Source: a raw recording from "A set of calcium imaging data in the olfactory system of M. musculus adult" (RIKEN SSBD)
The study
In vivo two-photon GCaMP imaging of the adult mouse olfactory system, from sensory neurons to mitral/tufted cells, comparing activity during nasal airflow (natural breathing, artificial sniffing or continuous flow) and during odors at several dilutions.

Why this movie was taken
It is one trial of a series with guaiacol 1:1000 or acetophenone 1:100 under periodic or continuous airflow. Here the label indicates guaiacol 1:1000 with continuous airflow instead of sniff pulses; the odor itself may be pulsed. The signal is thought to come from mitral/tufted dendrites in glomeruli (inferred; GCaMP variant not recorded). Both panels show the same 509 x 24 µm strip, 0.66 µm per displayed pixel. Top: fluorescence, fixed contrast, lightly smoothed. Bottom: dF/F against the mean of 47-52 s, 4 µm blur: black no change, red +30%, yellow +80%, white +150% or more, blue -25%, cyan -50%. 207 frames, 0.106 s apart, each the mean of 3 scans, cover 47.0-68.8 s of a 76 s recording. Stimulus times are not recorded; odor onset near 54 s is inferred from other trials. Motion, bleaching and detector offset are uncorrected; the strip shows only a thin slice of tissue.

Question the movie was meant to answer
Does fluorescence along the strip change around the presumed odor time under continuous airflow, and if so where, when and in which direction?

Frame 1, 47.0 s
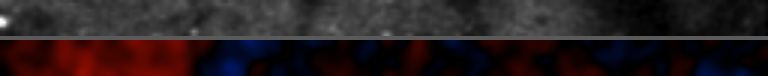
The tissue is the input layer of the olfactory bulb, where sensory axons expressing the same odorant receptor converge on a glomerulus and release glutamate onto the apical tufts of its mitral and tufted cells. Those tufts are the probable source of the GCaMP signal here, which rises when calcium enters during synaptic drive and spikes. Periglomerular and short-axon cells inhibit the network, so odors can excite some glomeruli and suppress others. In other work, sensory neurons respond to air pressure itself (PMC8007577), and sniffing packages input into rhythmic bursts. Continuous flow removes the imposed sniff rhythm, so the trial asks how guaiacol is represented without it.

The system is now in its presumed pre-odor state, but it is not silent. One stretch of neuropil, about 125 µm long at one end of the strip, sits roughly 10-15% above its own 47-52 s average and stops at a fairly sharp border, while the rest shows only deviations of a few percent. Mouse glomeruli have a median diameter near 78 µm (PMC12686850), so this is the span of one large or two ordinary glomeruli, and the dendrites there are probably in a shared spontaneous or airflow-driven calcium event. A block this uniform fits tissue motion less well. Darker gaps in the resting fluorescence may be vessels or interglomerular space.

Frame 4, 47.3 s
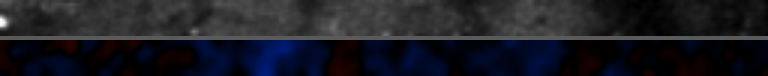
The calcium event in the end block is finishing. Its dendrites hold about 12% above baseline for roughly a tenth of a second, halve across the whole block by 47.2 s, and are back at their mean by 47.3 s. The block fades in place, with no front crossing it and no spread past its border, so the tufts probably stopped receiving drive together. In other work, shared sensory input, gap junctions and glutamate spillover synchronise the mitral and tufted cells of one glomerulus. Loss within about 0.2 s fits calcium extrusion after a short burst, followed by a fairly fast GCaMP, and supports a brief spontaneous or airflow-driven event rather than steady drive.

Farther along, two other stretches dip weakly, roughly 5% below their means, at slightly different moments. These may be lulls between their own bursts, since the reference averages such events in. Inhibition from the fading block is possible but not shown.

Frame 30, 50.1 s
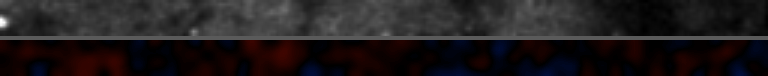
Separate patches of glomerular neuropil are now producing brief calcium events at different times, so this pre-odor activity is local and recurrent rather than one wave along the layer. A distant stretch about 70 µm long, the span of a single glomerulus, goes from slightly below its mean at 47.3 s to roughly 12% above it at 47.7 s, is back at baseline by 48.1 s, and rises again more weakly (6-9%) at 49.1 and 49.5 s. The end block is quiet at 47.7 s, rises 6-7% at 48.2-48.3 s, and is briefly 5% up at 49.5 s. The stretch beside the end block has its own event of about 7% at 49.9 s.

The two halves of each patch rise and fall together, while activity in one patch barely predicts that in another; this supports shared drive within a glomerulus. Tissue motion is unlikely, because lateral shifts stay near 0.1 µm. The rebound supports reading the earlier dip here as a lull between bursts. External tufted cells burst spontaneously in slices (PMC6620393) and could pace such events; airflow-driven sensory input is an alternative. By 50.1 s only weak deviations remain.

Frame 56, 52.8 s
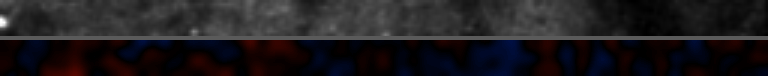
Neighbouring glomerular patches are still active at different times before the presumed odor. At 50.4-50.5 s the end block is about 5% above its mean. By 51.0 s the adjoining stretch, about 60 µm long, is roughly 9% up with fairly sharp borders while the end block sinks, reaching 7% low at 51.2 s; by 51.4 s both are almost back. This opposite movement across a border fits separate glomerular units. Lateral inhibition could produce it, but one alternation does not show it.

The more distant glomerulus is about 6% low at 50.8 s, and at 51.9-52.1 s it falls to about 8% low. The end block also dips 3-6%, and the middle patch briefly 4%, at 51.9-52.1 s. By 52.3-52.4 s they have recovered. A shared lull in sensory drive, or brief inhibition, could explain this. The tissue keeps its lateral position to about 0.1 µm and its fine texture is unchanged, so a focal shift is a weaker alternative. At 52.8 s only weak, patchy deviations remain, with no sustained response.

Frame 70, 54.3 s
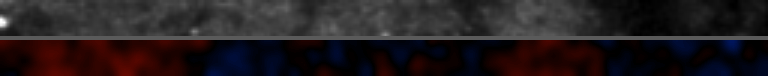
Two separated glomerular patches are weakly active together around the presumed odor onset, but an odor response cannot yet be told from their ongoing activity. The middle patch and the stretch beside the end block dip about 5% together at 53.1-53.2 s. The end block dips about 4% at 53.3 s, recovers at 53.6 s and dips again to 7% low at 53.9 s, while the adjoining stretch rises about 5%. By 54.1 s a more distant patch, about 70 µm long, is roughly 6% down. At 54.3 s that patch is about 4% up and the end block about 6% up, while the adjoining stretch is slightly low.

These two patches also rose together at 49.5 s, so they could share some airflow-driven input, but over the whole pre-odor period their signals are uncorrelated, so chance overlap is at least as likely. The end block and its neighbour again move oppositely, which supports separate glomerular units and leaves lateral inhibition possible. The rise is only about half the spontaneous event at 47.0 s; guaiacol drive would be more convincing if it persisted.

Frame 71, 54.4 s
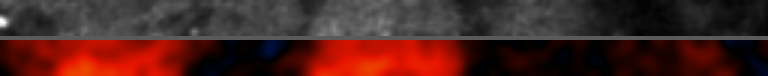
Two separated glomeruli are now strongly recruited together, making this the best candidate so far for the start of a guaiacol response. Within one frame (about 0.1 s), a patch about 100 µm long near the middle of the strip goes from its mean to roughly 28% up, with fairly sharp edges. The end block climbs from about 6% to about 25%, and to nearly 40% in parts. The stretch between them stays near baseline, and the patch that rose with the end block at 54.3 s has nearly faded. A spot near the far end is about 10% up.

The middle neuropil brightens while its landmarks stay in place, so calcium entry into the tufts explains this better than lateral motion. Such selective recruitment would fit sensory axons carrying guaiacol-sensitive receptors, with the silent stretch lacking that input or being held down by inhibition. The rise is already about twice any earlier event and involves two patches that had not been active together, which argues against another spontaneous burst; persistence would settle it.

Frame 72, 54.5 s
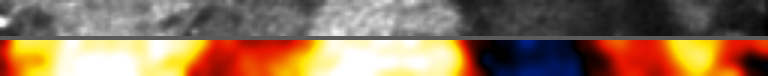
A large, patterned glomerular response is now under way, and guaiacol is its probable cause. In about 0.1 s, the end block and the middle patch climb from roughly 25-30% to about 135-140% above their means, with parts at or beyond the 150% display limit. This is about ten times the largest spontaneous event seen so far. The speed fits synchronous glutamate release from sensory axons, amplified by spiking and glomerular excitation, while the anatomy stays in place, which argues against motion.

The stretch between them, silent at 54.4 s, joins about one frame later and more weakly (about 35%). Scattered light could contribute, but the sharp border on the middle patch's other side suggests real calcium entry, perhaps from less sensitive input. A small spot near the far end reaches about 90%.

Beyond that sharp border, a patch about 70 µm long goes from faintly raised to about 5% below its mean, and 10% in places. Lateral inhibition could do this, but earlier dips were as deep, so persistence is needed.

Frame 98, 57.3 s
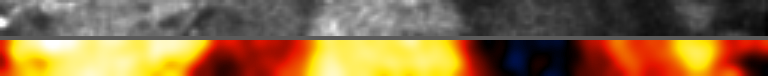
The guaiacol-driven glomeruli now fire in a regular train of calcium pulses, one every 0.6 s. Between 54.5 and 57.3 s the end block and middle patch peak together five times (54.7, 55.3, 55.9, 56.5 and 57.1 s), each time to the 150% display limit over much of both patches, and fall to about 85% and then 50-70% in between. The far-end spot follows. No such rhythm is present before the odor, so pulsed odor delivery is the likely pacemaker: 0.6 s is also the artificial sniff interval of this series. Slow natural breathing or an intrinsic network rhythm fits less well.

Repeated drive also runs down, unequally. The end block's peak fluorescence rise falls by about a fifth over five pulses and the middle patch's hardly at all, but the stretch between them drops from about 80% to 30%, and returns almost to baseline between pulses. Receptor adaptation, depression of axon release or growing inhibition could each do this to the more weakly driven glomerulus.

The patch beyond the sharp border does the opposite on every pulse: about 12% below its mean at the first peak and 5-8% at later ones, but up to 12-20% above it in most gaps. This fits lateral inhibition through periglomerular and short-axon cells with rebound; in slices, short-axon cells inhibit external tufted cells and dopamine boosts the rebound (PMC7304284). Out-of-phase input remains possible. Its resting texture is equally preserved at peaks and gaps, so a focal shift is unlikely.

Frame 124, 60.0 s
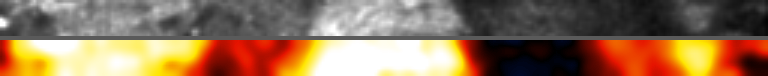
The pulse train continues without a break, and the strongly driven glomeruli have reached a steady level. The end block and middle patch peak again at 57.7, 58.3, 58.9 and 59.5 s, each time near or at the display limit, and fall to about 50-60% in the gaps between (57.4, 58.0, 58.6, 59.2 and 59.8 s). Peak height no longer declines, so sensory adaptation or depression has settled into balance with each new pulse of input. At 60.0 s the next pulse is nearly at its peak.

The stretch between the two glomeruli peaks at only 30% or so and returns to baseline in every gap, while both neighbours stay above 50%. Scattered light therefore cannot dominate its signal, and its input is probably weaker but carries the same timing. The far-end spot keeps step.

The opposing patch keeps its inverse rhythm. It rises about 10-22% in each gap but is now only 0-5% low at the peaks, weaker than the 12% dip at the first pulse. Release from lateral inhibition, or rebound after it, can explain a rise confined to the gaps; fading suppression would fit adapting inhibition, although out-of-phase input remains possible.

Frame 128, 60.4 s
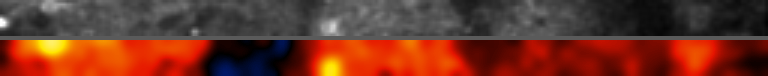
The tenth pulse of the guaiacol train is ending. The end block and middle patch peak at 60.1 s, at or near the display limit, and fall together to about 40% by 60.4 s. A fall at this moment is expected, since troughs have followed each peak by about 0.3 s, but this one already passes the 50-60% floor of recent gaps. Drive has therefore been withdrawn from both glomeruli at once and more completely than before. The far-end spot falls from about 115% to 37%, and the weak stretch drops just below baseline.

The opposing patch is about 4% low at the peak, turns upward at 60.2 s while its neighbours are still above 100%, and reaches about 16% up. This fits release from lateral inhibition or rebound, but the early turn equally allows out-of-phase input.

Two compact spots, about 12-17 µm across, stay near 80-100% while surrounding neuropil falls. They may be juxtaglomerular somata, which clear calcium more slowly than thin dendrites.

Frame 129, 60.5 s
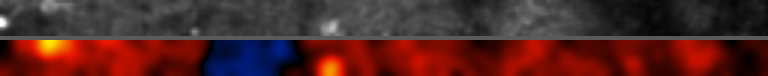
The guaiacol-activated glomeruli are still losing drive, and this collapse now goes well below every earlier gap in the train. In about 0.1 s the end block and middle patch halve from roughly 40% to about 20% above their means; the nine earlier gaps stopped at 50% or higher and had turned upward by this phase. With input withdrawn, calcium extrusion from the tufts would produce such a fall. A missed pulse, or the end of the odor, is now the likely reading; later frames must decide.

The stretch between them, about 60 µm long, drops as a unit from just below baseline to roughly 8% low, with sharp borders. Scattered light from its neighbours cannot take it below baseline, so its dendrites have probably lost ongoing activity, through lost input or inhibition.

The opposing patch holds at about 16%, now nearly matching the middle patch. The two compact spots also dim, to about 55-70%, but still lag the surrounding neuropil, as slower-clearing somata would.

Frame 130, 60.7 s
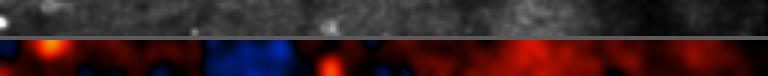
The guaiacol-activated tufts have now lost nearly all their evoked calcium, which no earlier gap did. In one frame (about 0.1 s) the end block and middle patch fall from roughly 20% to about 7% above their means, with small parts at or just below baseline. An eleventh pulse should be close to its peak by now, at about 60.7 s, and it is absent, so the odor train has probably ended after ten pulses. Halving or more per frame since 60.4 s suggests that little drive remains and calcium extrusion and GCaMP unbinding now set the pace.

The stretch between them stays about 10% low, so its reduced activity outlasts one frame. The opposing patch rises slightly, to about 19%, and is now the most elevated neuropil apart from the compact spots. That fits rebound or release from lateral inhibition and cannot be light scattered from its quiet neighbours. The two compact spots hold at about 40-50%, supporting slower clearance in probable somata.

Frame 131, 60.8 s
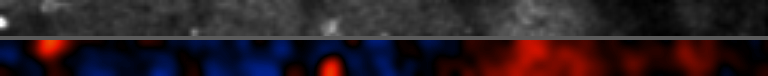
The guaiacol-activated tufts have now cleared their evoked calcium. The end block and middle patch, about 7% up at 60.7 s, lie within 1-2% of their means by 60.8 s, with scattered parts up to about 8% below. Calcium extrusion alone would bring them to rest, and nothing here yet requires active suppression, although their ongoing activity may be starting to pause as well.

The stretch between them, about 6% low, remains the only glomerular unit clearly under its mean as a whole. Withdrawn sensory input, lingering periglomerular inhibition or hyperpolarization after firing could each do this, and pre-odor lulls were as deep.

The opposing patch stays about 15% up. Opposite signs across the strip argue against a uniform brightness loss. The compact spots remain about 35% up. Over this decay they lose calcium with a time constant near 0.34 s, against about 0.22 s for the surrounding neuropil, which still fits slower-clearing somata.

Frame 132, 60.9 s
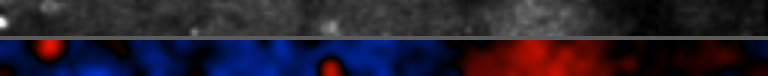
The formerly guaiacol-driven glomeruli are now sinking into a shared suppressed state instead of rebuilding. The end block and the middle patch, at baseline a frame ago, lie about 5-6% below their means, and the stretch between them about 11%. The pulse expected near 60.7 s has not come, so odor offset looks more likely than another pause. Because the signal passes through rest and keeps falling, paused spontaneous firing under lingering inhibition or after-hyperpolarization is plausible, although the dip in the two strong glomeruli still falls within the pre-odor range.

The opposing patch holds at about 16%, with a sharper border against the suppressed middle patch. Weak elevation beyond it, toward the far end, fades from about 5-10% to near baseline, so the sustained activity is confined to roughly one glomerular span. That fits local rebound or disinhibition. The compact spots ease to about 20-30%, still clearing slowly.

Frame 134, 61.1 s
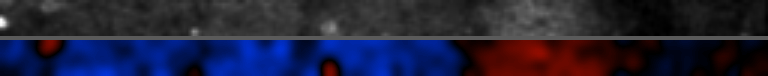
The post-response suppression is deepening and evening out across the guaiacol-activated glomeruli, with no sign of rebuilding about 1 s after the last pulse peak. By 61.1 s the end block and the middle patch lie about 11-12% below their means and the stretch between them about 15%, deeper than any earlier lull in those patches. This fits tufts whose ongoing firing has paused together, through lost sensory drive, lingering periglomerular inhibition or after-hyperpolarization.

The opposing patch is now fading in place, from about 16% to about 12% up, while its border with the middle patch stays sharp. Its neighbours are quieter than ever, so release from their inhibition alone would not predict this decline; rebound that runs down would, and so would a change in its own input. The compact spots decay to about 10-15%, still consistent with slowly clearing somata.

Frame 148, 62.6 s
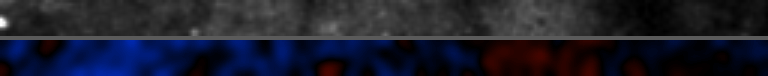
The guaiacol-activated glomeruli have stayed quiet for more than 2 s. With pulses every 0.6 s, about four have now failed to appear, so the odor train has almost certainly ended. The end block holds about 13-14% below its mean until 62.5 s and starts to ease, to 9% low, at 62.6 s. The middle patch is lowest (15%) at 61.3-61.7 s, then recovers steadily to 3% low by 62.6 s. The same dip follows the odor in other trials of the series. Because the signal sinks below rest and then climbs back, bleaching is not its main cause; paused firing is more likely.

The stretch between them recovers first: about 4% low at 61.6 s, 9% low at 61.8 s, then 4% up at 62.0-62.1 s before dipping again. It does this between two suppressed neighbours with sharp borders, so its tufts are probably resuming their own brief spontaneous or airflow-driven bursts.

The opposing patch nearly fades at 61.3 s, returns to about 11% by 62.2-62.5 s, and eases to about 4%. This recurrence suggests renewed ongoing activity or fluctuating disinhibition more than a single rebound.

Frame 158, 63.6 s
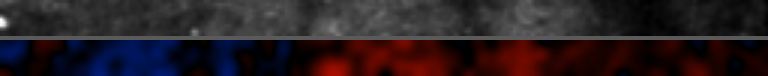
The glomeruli are resuming ongoing activity one by one, and the two strongly driven by guaiacol no longer move together. The opposing patch is at its mean at 62.7-62.8 s, then builds to roughly 9-11% above it by 63.0-63.5 s. The middle patch, around baseline until 63.4 s, reaches about 10% by 63.6 s, while the end block stays about 5-8% low. During the odor, those two surged together every 0.6 s, so this is probably a local spontaneous or airflow-driven burst, of pre-odor size, and not returning odor drive.

The opposing and middle patches are now both raised, so their opposition is not fixed. If the middle glomerulus does inhibit its neighbour, a burst this weak may not recruit enough inhibition to show it. The middle patch's recovery also argues against uniform bleaching. The end block's suppression, now nearly 3 s long but half as deep as before, outlasts the others and is therefore specific to that glomerulus.

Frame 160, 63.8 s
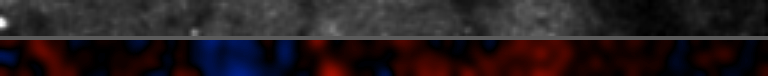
The end-block glomerulus is now leaving its post-odor suppression, while the middle glomerulus's burst is fading. The end block is still about 5% below its mean at 63.7 s, then returns to slightly above it by 63.8 s, with one small pocket about 10% up. Such a quick lift across the block suggests that its tufts are regaining ongoing drive, as inhibition, after-hyperpolarization or lost input eases. It also argues against bleaching as the main cause of the 3 s dip, and one frame does not show that recovery will hold.

The adjoining stretch stays about 5% low with a sharp border as the end block recovers. That again fits separately driven units, with lateral inhibition possible.

The middle patch slips from about 10% to 4%, apart from one brighter spot, so its burst is weakening within about 0.2 s. The opposing patch is near 10% at 63.7 s, then eases to about 7%.

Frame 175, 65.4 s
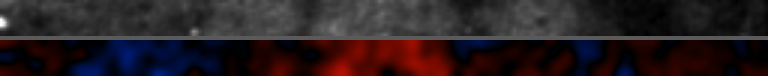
The glomeruli are back to weak, independent ongoing activity, with no sign of the 0.6 s guaiacol pulses. The end block rises above its pre-odor mean for the first time since the collapse, about 7% up at 63.9 s, and then hovers within a few percent of it, so its long suppression is over. The middle glomerulus is about 9% up at 64.1 s, eases to 4% at 64.6 s, then reaches 10-12% at 64.9-65.4 s. It no longer returns to its mean, so its tufts are probably in repeated spontaneous or airflow-driven events on a slightly raised level; a small lasting focal change could add to that.

The opposing patch weakens with the middle one at 64.6 s and recovers with it by 64.8 s, but falls to near baseline at 65.4 s as the middle peaks. Their coupling therefore varies; shared input with intermittent lateral inhibition could do this.

The stretch beside the end block is lowest (about 9%) at 64.8 s, sharply bordered by the raised middle patch, and near baseline by 65.4 s. The end block's inner part sinks about 4% below its mean by then, a lull of pre-odor size.

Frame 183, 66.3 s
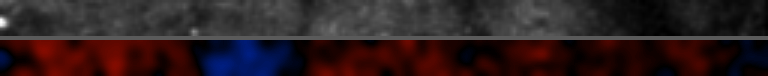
The end-block glomerulus produces its strongest event since the guaiacol response collapsed. Its inner part, about 4% low at 65.4 s, is near baseline by 65.6 s, and by 66.2-66.3 s most of the block is about 8-9% up. Its tufts are probably bursting spontaneously or with airflow again, at pre-odor size. Such full events argue against bleaching or lasting focal drift as the main cause of the long dip.

The adjoining stretch has its own brief burst, reaching about 8-10% up at 65.8-65.9 s, then falls to 3% low at 66.2 s and 8% low at 66.3 s, sharply bordered by raised neighbours. This fits lateral inhibition as the end block strengthens, but both first rose together, so separate timing fits equally well.

The opposing patch dips about 7% at 65.7 s and recovers within a frame or so, while the middle patch stays 6-10% up and the far-end spot climbs to about 8%. No odor-sized drive returns.

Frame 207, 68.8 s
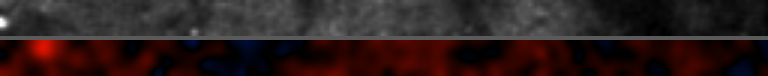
The glomeruli end the movie in weak, shifting ongoing activity, with no odor pulses more than 8 s after the last one. The end block's burst is brief, falling to its mean by 66.4-66.7 s. Its tufts rise again to about 7% at 67.5 s and 6-9% at the end. The middle glomerulus stays above its mean throughout, reaching about 12% at 67.5 s, and the far-end spot is also raised, to about 8-12%; slow after-activity could do this, or a small lasting focal change. The opposing patch is about 3% low at 66.7 s, jumps to 12% up at 66.9 s, and is slightly low again at 68.4 s. The adjoining stretch loses its dip by 67.1 s while the end block is low, which fits eased inhibition, but it stays near baseline when the block re-excites at 67.5 s, so simple lateral inhibition is not enough.

One compact spot in the end block, about 17 µm across, stands out from 67.1 s and reaches about 25-30% at 68.8 s while its surroundings stay near 5%. It may be a juxtaglomerular soma or a small tuft branch firing independently, although dim resting fluorescence beside it could inflate its dF/F.

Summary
Sensory axons sharing a receptor drive mitral and tufted dendrites in each glomerulus, while local interneurons inhibit the network. The probable dendritic GCaMP signal reports the balance. From 47.0 to about 54.3 s, glomerulus-sized patches produced brief, mostly independent events of up to about 12%, so the network was active before the presumed odor. At 54.4 s the end block and a middle patch rose together, reaching about 135-140% by 54.5 s. A far-end spot joined, and the stretch between them responded more weakly. The response was a train of ten calcium pulses, one every 0.60 s, peaking from 54.7 to 60.1 s and falling to about 50-85% in between. The end block's peak rise ran down by about a fifth and then held; the middle patch's fell by about a tenth; the stretch's fell from about 80% to 30%. A patch beyond the middle one moved inversely on every pulse. After the tenth pulse the driven glomeruli lost their calcium by 60.8 s and sank about 15% below their means, probably through paused firing. The middle patch recovered by about 62.7 s, the end block by 63.8-63.9 s. Weak, shifting activity continued to 68.8 s, with the middle patch staying slightly raised.

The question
Answered for this trial, with limits on cause. Fluorescence clearly changes near the presumed odor time, and the change is selective. The end block and middle patch begin a large rise at 54.4 s and pulse ten times until 60.1 s; a far-end spot and the intervening stretch rise less. The patch beyond the middle one dips about 12% at the first peak and 0-8% at later ones, and rises by up to about 20% in the gaps. From 60.9 to 62.5 s most driven tissue is below baseline. The second guaiacol trial under continuous airflow repeats the pattern, ten pulses included. The two acetophenone trials with continuous airflow excite the same patches, so the map here is not specific to guaiacol. Stimulus times and a blank trial are missing, so odor as the cause remains probable. In the periodic-airflow trials all patches already follow a 0.6 s rhythm before the odor; under continuous flow that rhythm appears only during the response.

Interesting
1. The response is paced at 0.60 s although airflow is labelled continuous. All six trials examined show ten odor-time pulses at 0.60-0.61 s, and the continuous-airflow trials show no clear rhythm of this kind beforehand, so pulsed odor delivery is the likely source, rather than breathing or the network. I am very confident of the spacing, fairly confident of the source. Recording the valve signal and giving a steady odor would test this.

2. The patch beyond the middle glomerulus dips with each pulse and rises in each gap, in both guaiacol trials and with acetophenone. The dips fade over the train. Its fine texture is the same at peaks and gaps, so focal shift is unlikely. Lateral inhibition with rebound is plausible, but under periodic airflow before odor this patch is already active about 0.1 s ahead of its neighbours, so differently timed input is a real alternative. Confidence in the inverse rhythm is high, in inhibition moderate. Locally blocking GABA receptors or silencing short-axon cells would test it.

3. Two compact spots lose calcium more slowly than neuropil after the last pulse (about 0.34 against 0.22 s), as somata might. The isolated spot at 68.8 s lies about 4 µm from one of them, more than measured lateral drift, so it overlaps it but need not be the same cell. Confidence is low to moderate. Higher-resolution imaging with a cell-type label would test this.

